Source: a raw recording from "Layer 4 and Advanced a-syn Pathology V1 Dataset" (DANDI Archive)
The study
Alpha-synuclein preformed fibrils (PFFs), which seed Lewy-like aggregates, were injected into mouse primary visual cortex (V1), and neuronal calcium was imaged there in living mice months later. The file does not say whether this mouse received fibrils or was a control.

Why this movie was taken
It is one of many runs following V1 activity, here 11 months after injection. The run is labelled DG, read as drifting gratings; stimulus times are not stored. Two-photon imaging shows jRGECO1a (Thy1-jRGECO1a mouse), a red calcium indicator in excitatory neurons that brightens when they fire; it does not label aggregates. Left: fluorescence, fixed contrast. Right: same field, dF/F above each pixel's 30th percentile in this clip, black 0% to white +86%; fine speckle is noise, embossed edges are tissue motion. The 150 frames cover 0 to 59.6 s of clip time, about 0.4 s apart, from raw frames 88-687 of 1500 (10 per s), 4 averaged per frame. Frames were rigidly aligned (largest shift 6 px), smoothed over neighbouring frames and in space, and reduced from 512 to 320 px, so brief or faint events are blurred. Bleaching is uncorrected. Spatial scale is not recorded; the view may be rotated or mirrored.

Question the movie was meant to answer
Which cells or regions in this V1 field change in calcium signal during the run, when, and how strongly?

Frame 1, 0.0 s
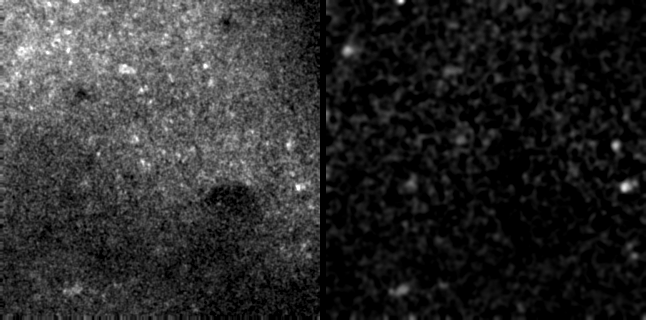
This is a patch of excitatory network in mouse primary visual cortex, seen in the living animal 11 months after the fibril-seeding time point. Visual input reaches V1 from the thalamus, mainly through layer 4, and local excitation and inhibition make each pyramidal cell respond to particular edge orientations and directions. When such a cell fires, voltage-gated channels admit calcium, which binds jRGECO1a and brightens it; as calcium is pumped out the signal halves within about 0.1-0.4 s in V1 (Thy1 lines 110-180 ms, viral expression 390 ms; PMC6181368), so brightness lasting a second or more implies repeated spiking. The run asks which cells do this, probably during gratings, and how strongly. In other work, alpha-synuclein aggregates disturb synapses and excitability, but this mouse's treatment is unknown and no aggregate is labelled.

At the start the network is sparsely active. Only a handful of compact sites stand well above their own baseline, the strongest being two neighbouring sites at one margin, with others scattered far apart, while most of the neuropil stays at noise level. Many bright puncta in the fluorescence show little dF/F, so they probably reflect high resting signal or indicator accumulated in lysosomes, as known for jRGECO1a (PMC4846379), rather than firing. The dark oval gap is probably a blood vessel, which excludes indicator or shadows tissue below.

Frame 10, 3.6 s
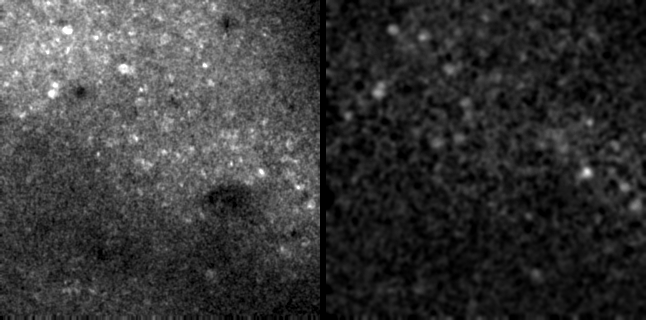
The active ensemble changes hands. One neuron at the margin beside the vessel's side of the field stays at the top of the scale from about 1.2 to 2.0 s, is still high at 2.4 s and has only about halved by 3.2 s, far longer than a single-spike transient would last, so it likely fired a sustained burst. Its neighbour had already faded by 1.6 s, so the two do not share one drive. A cell at the opposite margin falls away between 2.0 and 2.4 s.

After this lull, the neuropil begins to brighten at 3.2 s, more clearly by 3.6 s, when a different scattered set of cells turns on, strongest in one next to the vessel. The diffuse rise sums calcium in many axons and dendrites, so shared input has probably reached the patch, with only some somata driven strongly. A new grating could do this by recruiting differently tuned cells; arousal or spontaneous activity remain alternatives. The resting structure of the tissue does not change, which makes a focus shift an unlikely cause.

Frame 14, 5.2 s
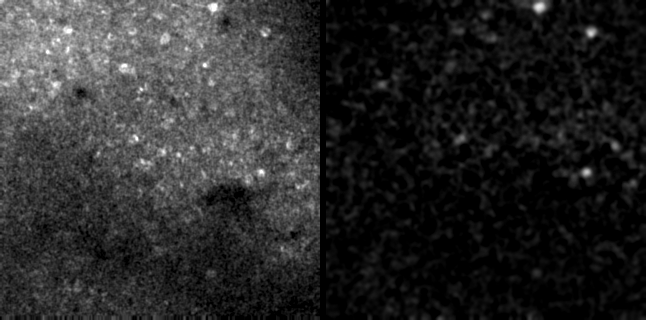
The shared input now drives a full population response, which ends within about a second. Neuropil calcium crests at 4.0 s, about 15% above its resting level, and is already falling at 4.4 s, while scattered neurons join in, including several in the middle of the field. The vessel-side cell is among the strongest from 4.0 to 4.8 s. Neuropil then drops by 4.8 s and is near baseline at 5.2 s, and most somata fade with it. This is about what jRGECO1a decay would give if spiking largely stopped, through withdrawn input, recruited inhibition or adaptation.

The members are not synchronous. A paired site at the margin farthest from the vessel peaks at 4.0–4.4 s and fades quickly, while two cells along another margin only become strong at 4.4 s and still glow at 5.2 s, with the vessel-side cell weaker. With the resting tissue structure steady, such staggered timing argues for cell-specific tuning or local recurrent drive on top of common input rather than a focus shift. A grating response fits, but stimulus timing is unknown.

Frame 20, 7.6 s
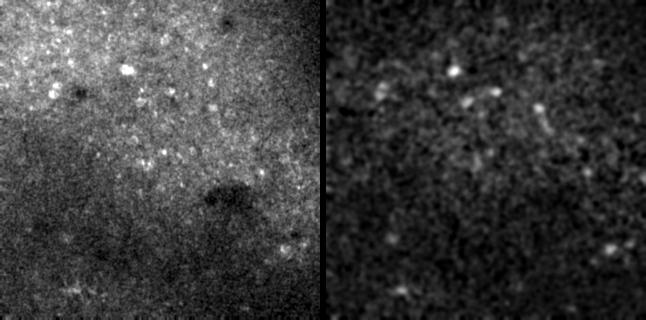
The network falls back to near silence, then a second population response begins about 4 s after the onset of the first. The two late margin cells and the vessel-side cell are weak or gone by 6.0 s, consistent with indicator decay after spiking stops. Through 6.8 s the neuropil stays at baseline, with only a few modest mid-field sites persisting, so shared drive is probably low.

At 7.2 s neuropil calcium rises across much of the patch, and one neuron leads. By 7.6 s it is the strongest, joined by several others nearby and by cells farther off, while the two margin cells stay silent and the vessel-side cell is only beginning to climb. Common input has probably returned but favours other cells, as a differently oriented grating would, though two episodes cannot establish a stimulus rhythm. One new site has an elongated tail, perhaps a calcium-filled dendrite. The brain also steps slightly sideways at about 7 s, so the mouse may have moved, but the resting structure still matches after alignment, so refocusing probably adds little.

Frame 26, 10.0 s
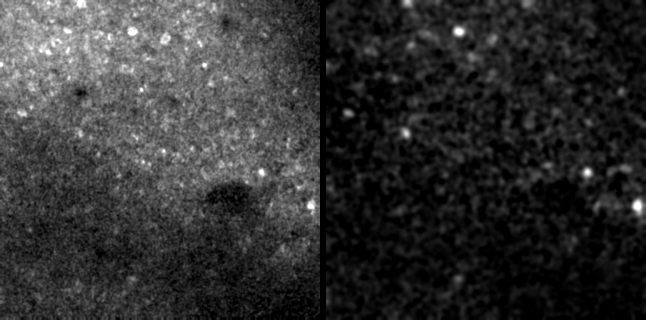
The second population response comes as two crests, and the cells change over between them. Neuropil calcium peaks at 8.0 s, about 16% above rest, dips only slightly at 8.4 s and recovers to about 15% at 9.2 s, so shared drive probably returns before the first wave has cleared. The neuron that led it fades from 8.0 s, while a paired site on the far side from the vessel is strongest at 8.0–8.4 s; by 8.8 s most of this group is weak. With the second crest other cells peak, including two in the upper field at about 9.2 s.

The vessel-side cell bridges both crests, staying near the top of the scale from 8.4 to 9.6 s and still bright at 10.0 s, so it is probably spiking repeatedly. A neuron at the nearby margin climbs from about 8.8 s, and an upper-field neuron reaches the top of the scale at 9.6–10.0 s. By 10.0 s neuropil has fallen to about half its peak but not to baseline, so these late cells outlast the crest while some shared drive continues. Local excitation or tuning to a later stimulus phase could sustain them. Ring-shaped somata, probably with indicator excluded from their nuclei, become easier to see.

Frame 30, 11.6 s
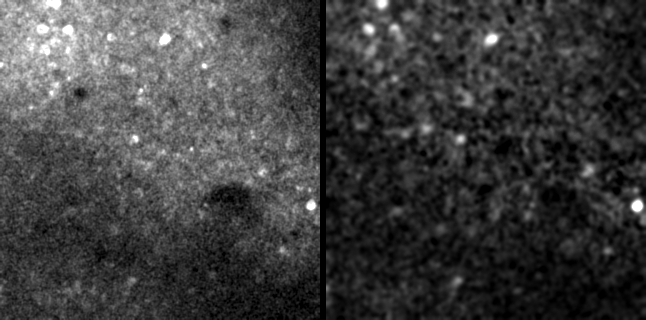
The network passes activity between single cells while shared drive is partly withdrawn, then starts a third population response. The margin neuron near the vessel is at the top of the scale from 10.4 to 11.6 s, about 2.8 s since it began to rise, so it is probably still spiking, whereas the vessel-side cell fades from 10.0 s. Across the field, one neuron dims by 10.8 s as its neighbour turns on at 10.4 s and also stays at the top of the scale to 11.6 s. That neighbour was already visible as a dim soma before brightening, which favours real calcium entry over a focus shift. Another cell beyond them joins at 10.8 s and saturates too, and a steady mid-field cell declines from 11.2 s.

By 11.6 s neuropil calcium is rising broadly and new sites appear, including one in mid-field. With onsets near 3.2, 7.2 and now about 11.2–11.6 s, the roughly 4 s spacing makes a repeating stimulus more likely than the second episode alone allowed. The resting structure of the tissue also begins to depart from its usual pattern from about 10.8 s, so the brain is probably being displaced. The mouse may be moving or aroused, which could boost firing as well as shift the plane.

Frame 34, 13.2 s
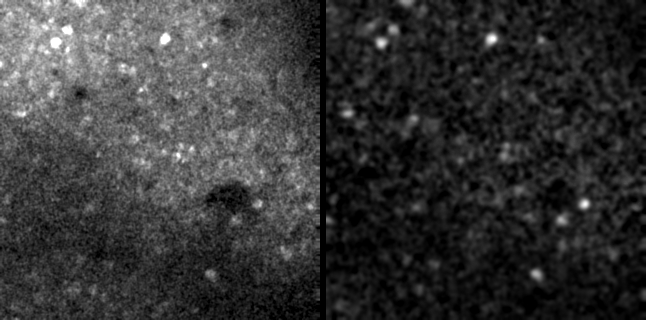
The third population response is the strongest so far, and its shared signal runs down over about two seconds. Neuropil calcium peaks at 12.0 s, about 21% above rest, stays high at 12.4 s, and is still clearly raised at 13.2 s, so common input, or its decay, is more drawn out than before. A group at the upper margin is near the top of the scale at 11.6–12.0 s and two mid-field neurons brighten with it; most have faded by 12.8–13.2 s. The long-active margin neuron also dims from 12.4 s and is almost gone by 13.2 s, slower than indicator clearance alone, so its spiking probably tapered off. The upper-middle neuron stays strong throughout.

Against this decline, a cell at the vessel's edge appears at 12.4 s and is strongest at 12.8 s; a nearby cell and one farther off also stand out by 13.2 s. These could be late-firing neurons, but the resting tissue structure departs most from its usual pattern here and the dark vessel gap narrows by about a quarter, so brain displacement probably accounts for part of the turnover. Movement or arousal could also explain the size of the response.

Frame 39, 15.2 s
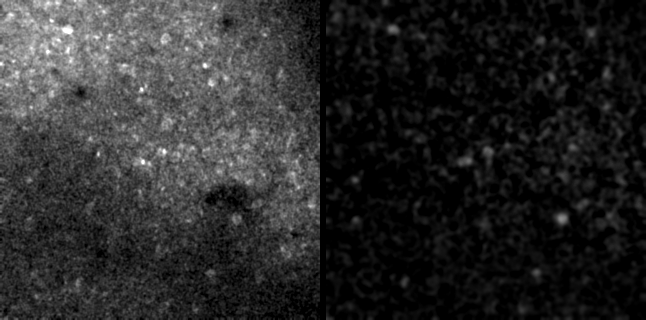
The network winds down toward quiet, with the last active neurons switching off one by one. Neuropil calcium is still raised at 13.6 s and sinks slowly to near its resting level by 15.2 s, though not as low as between the first two responses. The cell at the vessel's edge fades first, by 13.6 s, as its neighbour just below the vessel climbs to a peak at 13.6–14.0 s. A mid-field neuron turns on at 13.6 s and is strongest at 14.0–14.4 s. Their late rise, as neuropil calcium falls, again suggests cell-specific or local drive, perhaps a response to stimulus offset.

The neuron far from the vessel declines gradually from 13.6 s, slowly enough that some spiking probably continued as it faded. It and the cell below the vessel remain visible as dim, ring-shaped somata as their signals drop, while the tissue structure returns to its usual pattern by about 14.8 s. Falling calcium therefore fits better than loss of focus here, though focus may have contributed earlier. By 15.2 s only the cell below the vessel stands out modestly, and no fourth neuropil rise has begun.

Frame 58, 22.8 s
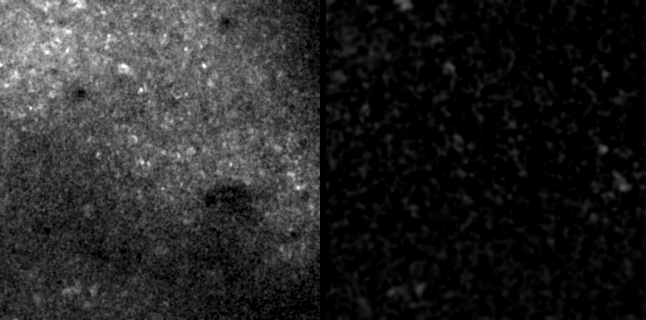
The network delivers two more population responses with different members, then falls nearly silent. Neuropil calcium crests at 16.0 s, about 8% above rest, with two mid-field neurons active, and is back at baseline by 17.2–17.6 s. The next response crests at 20.0 s, about 9%, and is longer and richer in active cells. It begins with an early group: cells at three margins, including a neighbouring pair, turn on from 18.4 s and are strongest at 18.8–19.2 s, about a second before the neuropil crest. By 20.4 s these have mostly faded, and a different group is strongest.

One of this later group is a mid-field neuron already active at 16.4 s, now with a short bright extension that may be a dendrite. Another brightens from a soma dimly visible at 15.2 and 19.2 s, which favours calcium entry, and the cell below the vessel reappears modestly. Common input probably recruits recurring but differently timed or differently tuned cells.

By 21.6–22.8 s neuropil and almost all somata are at baseline, so shared drive has probably lapsed. With crests at 4, 8, 12, 16 and 20 s, the response follows a regular 4 s cycle, as a repeating grating sequence would produce.

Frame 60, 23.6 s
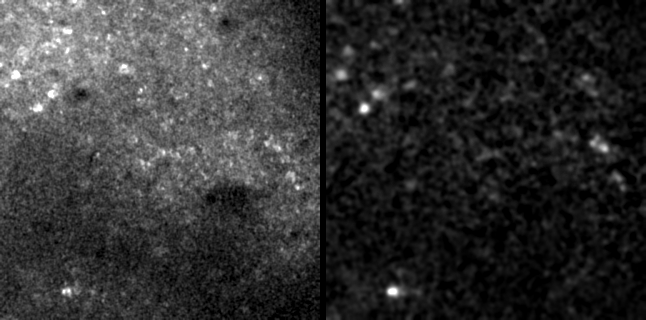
A new population response starts out of the silence, and individual neurons lead the shared signal. At 23.2 s a loose cluster at one margin, a neuron of the lower-margin pair and a site across the field beyond the vessel gain calcium while neuropil is only slightly raised. By 23.6 s neuropil has brightened modestly across the patch, and the strongest cells in the first two groups near the top of the scale, about +86%. The cluster recruits unevenly: one cell leads and its close neighbour becomes clear only at 23.6 s, as different tuning or thresholds under common input would predict.

Several of these leaders also led the response that crested at 20 s, so they form a recurring early group, perhaps cells that respond to stimulus onset or to a feature shared by both stimuli. The lower-margin neuron was a dim soma at 22.8 s, and it brightens far more than its neighbour, while the resting tissue structure stays matched. Calcium entry therefore fits the onset better than refocusing.

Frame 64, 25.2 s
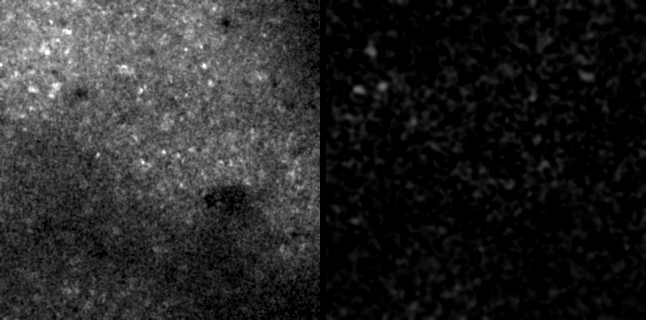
The sixth clear population response crests at 24.0 s, passes between neighbouring cells and collapses within about a second. Neuropil calcium reaches about 11% above rest, stays broadly raised at 24.4 s, drops sharply by 24.8 s and is at baseline by 25.2 s, so common input has probably ended or been inhibited. Within the marginal cluster, the first leader is still strong at 24.0 s as a third cell brightens beside its neighbour. That third cell dominates at 24.4–24.8 s and is dim by 25.2 s, outlasting the shared drive, as late tuning or local excitation would allow. A mid-field neuron joins at 24.0–24.4 s, and a ring-shaped cell beyond the vessel glows weakly to 24.4 s before fading.

The first leader and the lower-margin neuron roughly halve between 24.0 and 24.4 s and halve again by 24.8 s. In V1 of related Thy1-jRGECO1a mice the signal halves in 0.11–0.18 s (PMC6181368), so this is well within ordinary clearance once spiking stops, and no loss of focus is needed. The whole cluster therefore seems to switch off in the order it switched on.

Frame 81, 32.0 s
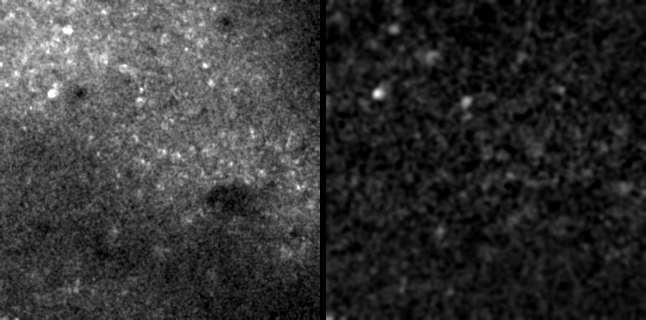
The network produces another population response, falls silent and begins the next one, and some of the same cells take part in both. Neuropil calcium is at baseline at 26.4 s, with one modest upper-cluster cell active, rises by 27.6 s and crests at 28.0 s, about 8% above rest. Two neurons beyond the vessel and the lower-margin pair stand out at 27.2–27.6 s, before the crest, and are gone by 28.8 s. The pair and one of the two also led the response that crested at 20 s, so the early group recurs. Two other cells, one near the upper cluster and one mid-field, peak with the crest and persist weakly. By 29.6 s the patch is silent, so shared drive has probably lapsed.

One margin neuron, the one that burst at 1.2–2.4 s, fires alone at 30.8 s with neuropil still quiet, then fades by 32.0 s as neuropil brightens again. The two persistent cells return at the same positions. They have brightened in nearly every response so far, so they are broadly driven rather than selective for one stimulus, while the early group stays almost silent. Crests at 28.0 and 32.0 s continue the 4 s cycle, in tissue whose resting structure is steady.

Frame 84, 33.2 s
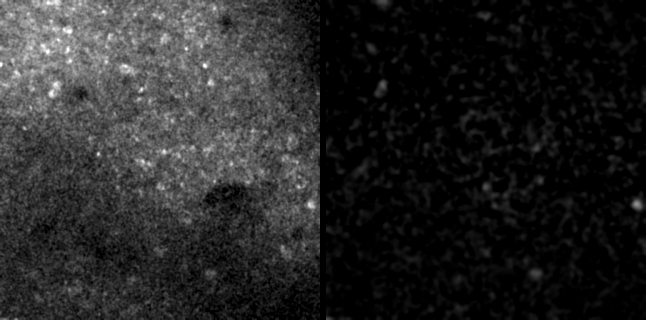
The population response that was starting at 32.0 s is already at its crest, is about as large as the two before it, and again ends as a relay of single cells. Neuropil calcium is about 10% above rest at 32.0 s, stays raised at 32.4 s, falls by 32.8 s and is at baseline by 33.2 s, so common input has probably lapsed or been inhibited. The leading neuron beside the small upper dark gap declines stepwise from 32.0 s, while its touching neighbour brightens at 32.4 s, matches it by 32.8 s and then fades. The same order, this neuron first and its neighbour about half a second later, was seen in the response that crested at 24 s. Such an offset suggests different tuning, thresholds or a local connection under shared input. The mid-field pair is clearest at 32.4 s and nearly gone by 33.2 s.

As shared drive falls, a small site near the large vessel peaks at about 32.4–32.8 s, and a neuron at the margin beyond the vessel becomes the strongest by 33.2 s, with a weaker, rounded soma below the vessel. The tissue structure is steady here, so these are probably late-firing cells rather than cells brought in by refocusing.

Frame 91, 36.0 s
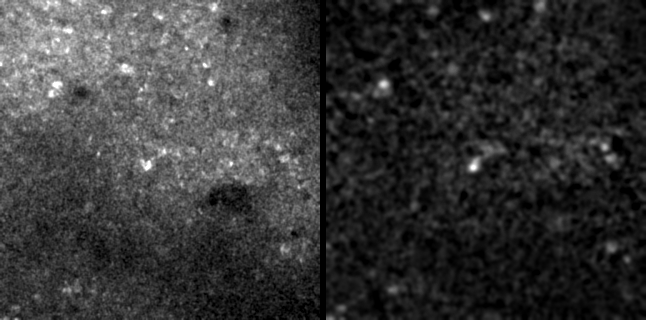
The network goes silent and then builds another population response in which individual neurons lead the shared signal. The neuron at the margin beyond the vessel fades by 34.0 s, with neuropil calcium at baseline. At 34.4 s a cell beside the small upper dark gap, the pair at the lower margin and faint sites beyond the vessel turn on. By 35.2 s a mid-field neuron, inactive at 34.4 s, is near the top of the scale, and it stays there to 36.0 s, probably spiking repeatedly.

Neuropil brightens clearly only at 35.6–36.0 s, as the lower pair and the strongest cell beyond the vessel weaken. These two groups also rose before the neuropil at about 19 and 27 s, so their lead of roughly a second is a repeatable property rather than chance. They may respond to stimulus onset or to weaker or differently tuned input before drive becomes widespread. The crest at 36.0 s again fits the 4 s cycle.

The lower pair and mid-field cell were dimly visible before brightening, favouring calcium entry. The curved strand beside the mid-field cell at 36.0 s may be a dendrite, but it cannot be traced to that soma.

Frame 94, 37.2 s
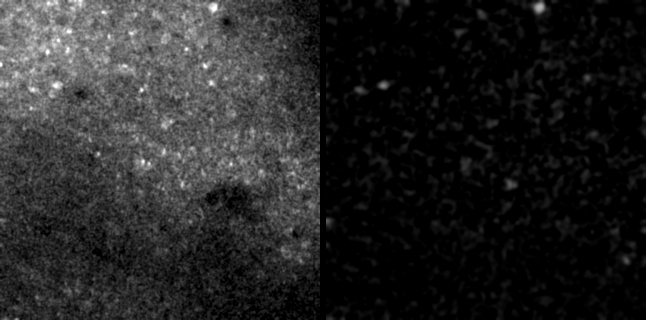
The population response peaks and collapses, and again two single neurons carry on as shared drive falls. Neuropil calcium crests at 36.0 s, about 11% above rest, stays raised at 36.4 s, drops by 36.8 s and is at baseline by 37.2 s, so common input has probably lapsed or been inhibited. The neuron beside the small upper dark gap peaks at 36.4 s, holds at 36.8 s and is dim by 37.2 s, about as indicator clearance would predict. A neuron at the margin by a second small gap rises from a dim spot at 36.0 s, is strongest at 36.8 s and outlasts the others. It was already visible before brightening, so late spiking fits better than refocusing.

The mid-field neuron instead falls by nearly two thirds between 36.0 and 36.4 s and is near baseline by 36.8 s. Clearance of jRGECO1a is fast enough for this, so it probably stopped spiking abruptly while its neighbours continued. The strand beside it persists to 36.8 s, so its link to that cell is now less certain. A small site nearer the vessel brightens modestly by 36.8 s.

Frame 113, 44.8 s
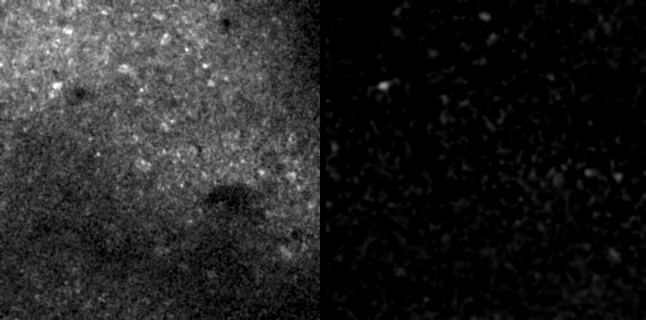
The network falls nearly silent, gives one broad population response whose members turn over as it runs down, then only a faint one. Neuropil calcium is at baseline at 38.4 s, crests at 40.0 s, about 7% above rest, and is almost back at rest by 40.8–41.2 s. A much smaller rise of a few per cent follows at 44.0 s. Common input therefore probably keeps its 4 s cycle but drives the patch more weakly each time, through adaptation, lower arousal or less effective stimuli.

Two touching neurons beside the small upper dark gap fire in the same order both times. The lower peaks at 40.0 s and the upper at 40.4 s, outlasting it; neither is active at 42.4 s; then the lower rises at 43.6–44.0 s and the upper at 44.4–44.8 s, with neuropil almost quiet. The lower also led at about 24, 32 and 35 s, so this is a repeated sequence rather than simple alternation, and different tuning or a local connection could produce it. Beyond the large vessel, one neuron fires on its own at 42.4–43.2 s and is near baseline by 44.0 s. A lower-margin cell is bright at 39.6 s, absent at 40.8 s and weakly back at 42.4 s, probably through renewed spiking, since the tissue structure is steady.

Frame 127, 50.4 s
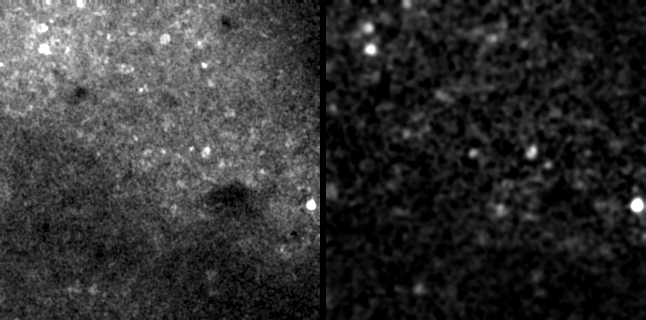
The network stays nearly silent for a few seconds, gives one faint shared rise, then starts a stronger one early. One upper-margin neuron fires strongly and alone at 45.2–45.6 s, and a few scattered cells follow at 46.0–46.4 s, showing that single cells can be driven with neuropil calcium near baseline. Neuropil brightens faintly at 48.0–48.4 s with few somata active, on the 4 s cycle, dips slightly at 49.2 s, then climbs to about 8% above rest at 50.4 s. This second climb falls midway between expected crests, so it probably has another source, such as arousal, movement or spontaneous activity.

The margin neuron beyond the large vessel glows modestly at 46.4–46.8 s, is lost by 48.4 s, then returns strongly at 49.6 s and reaches the top of the scale by 50.0–50.4 s, so it probably fired repeatedly. Two mid-field cells turn on at 49.6–50.0 s and an upper pair is strong by 50.4 s. The margin neuron and upper pair were also among the long-active cells at about 10–12 s. From 49.6 s the brain slides sideways and its resting structure changes, as it also did then, so the mouse probably moved. Movement-related excitation, or a slightly different plane, could recall the same cells.

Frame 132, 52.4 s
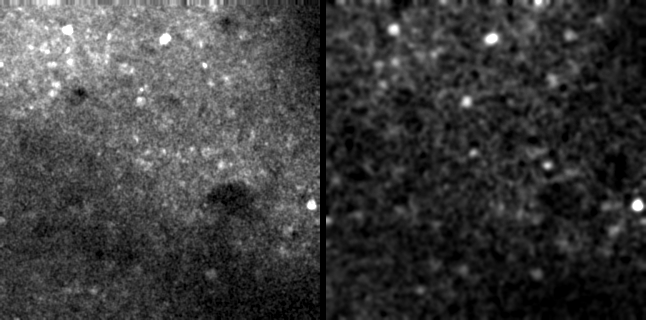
Shared drive slackens and then returns more strongly within about a second, and activity passes to different neurons. Neuropil calcium falls to about 5% above rest at 51.2 s, never reaching baseline, then rises steeply to about 14% at 52.0–52.4 s. Common input has probably come back, now in step with the 4 s cycle, as the second crest since 48 s.

The margin neuron beyond the large vessel stays near the top of the scale throughout, so it probably keeps spiking across both episodes. The upper pair holds to 51.2 s and then fades. A neuron just above the vessel is strongest at 51.2–52.0 s, bridging the lull, and is still well raised at 52.4 s. The upper-middle neuron climbs from a dim ring to near saturation by 52.0 s, favouring calcium entry. Another mid-field cell peaks at 52.0 s; it has joined nearly every population response, so this is its usual cycle-locked firing. A different mid-field cell falls by more than half at 50.8 s, quickly but within the range of indicator clearance.

The brain is moving sideways during this interval and its resting structure differs from usual, so some change of plane may add to the turnover. The strong, long discharges also fit movement or arousal, since locomotion raises visual responses of V1 pyramidal cells (PMC5030095).

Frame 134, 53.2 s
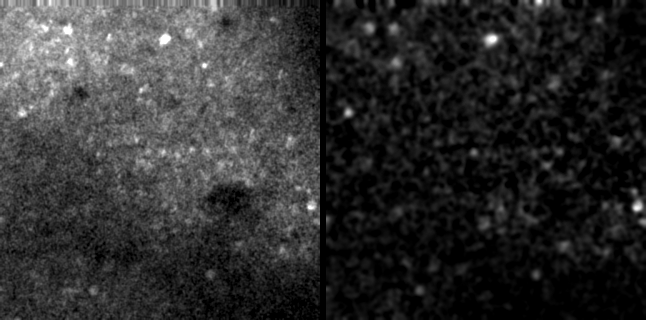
Shared drive lapses again: neuropil calcium falls at 52.8 s and is down to roughly a third of its peak by 53.2 s, though not yet at baseline. Common input has probably ended or been inhibited, while a few neurons outlast it.

The upper-middle neuron stays near the top of the scale at 52.8 s and dims only slightly by 53.2 s, so it probably kept spiking as neuropil fell. The margin neuron beyond the vessel is still strong but now clearly weakens, suggesting its discharge of more than three seconds is slowing. The mid-field cell is faint by 52.8 s and lost by 53.2 s, whereas an upper-left neuron holds to 52.8 s before fading; this staggered shutdown points to cell-specific spiking.

A site at the margin opposite the vessel appears faintly at 52.8 s and is clear by 53.2 s. The same site was active at about 13–15 s, after the other long response, so it is probably a late-firing cell; but the brain is shifted farther from its usual position here than in most of the run, so slight refocusing may contribute.

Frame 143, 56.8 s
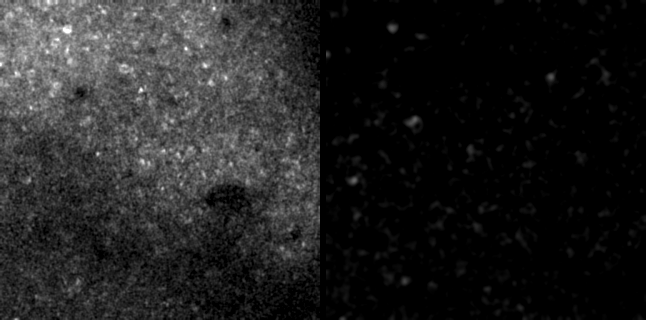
The network lets its last strong cells fall silent, passes activity through a few mid-field neurons, and gives only a weak population response. The upper-middle neuron dims at 53.6 s and is a faint ring by 54.4 s, and the margin neuron beyond the vessel also fades, so their long discharges have probably ended. The late margin site opposite fades stepwise from 53.6 to 55.2 s, taking more than a second to halve, which is slower than clearance and suggests that it kept firing at a falling rate.

With neuropil calcium low, a neighbouring mid-field pair is active at 54.4–55.2 s, and the soma below the vessel brightens and fades over a slightly later period. Both suggest cell-specific drive, although the brain is still sliding back to its usual position until about 56 s, so refocusing may contribute.

At 56.0 s neuropil crests only 2–3% above rest and scattered cells join, including the mid-field neuron seen in most earlier responses. It falls on the 4 s cycle, so common input probably arrives but drives the patch weakly. By 56.8 s the patch is unusually quiet, about 5% below its usual resting level; one weakly active soma shows a ring, probably nuclear exclusion of indicator. Bleaching may deepen this low, but the resting structure is back to normal, so defocus does not explain it.

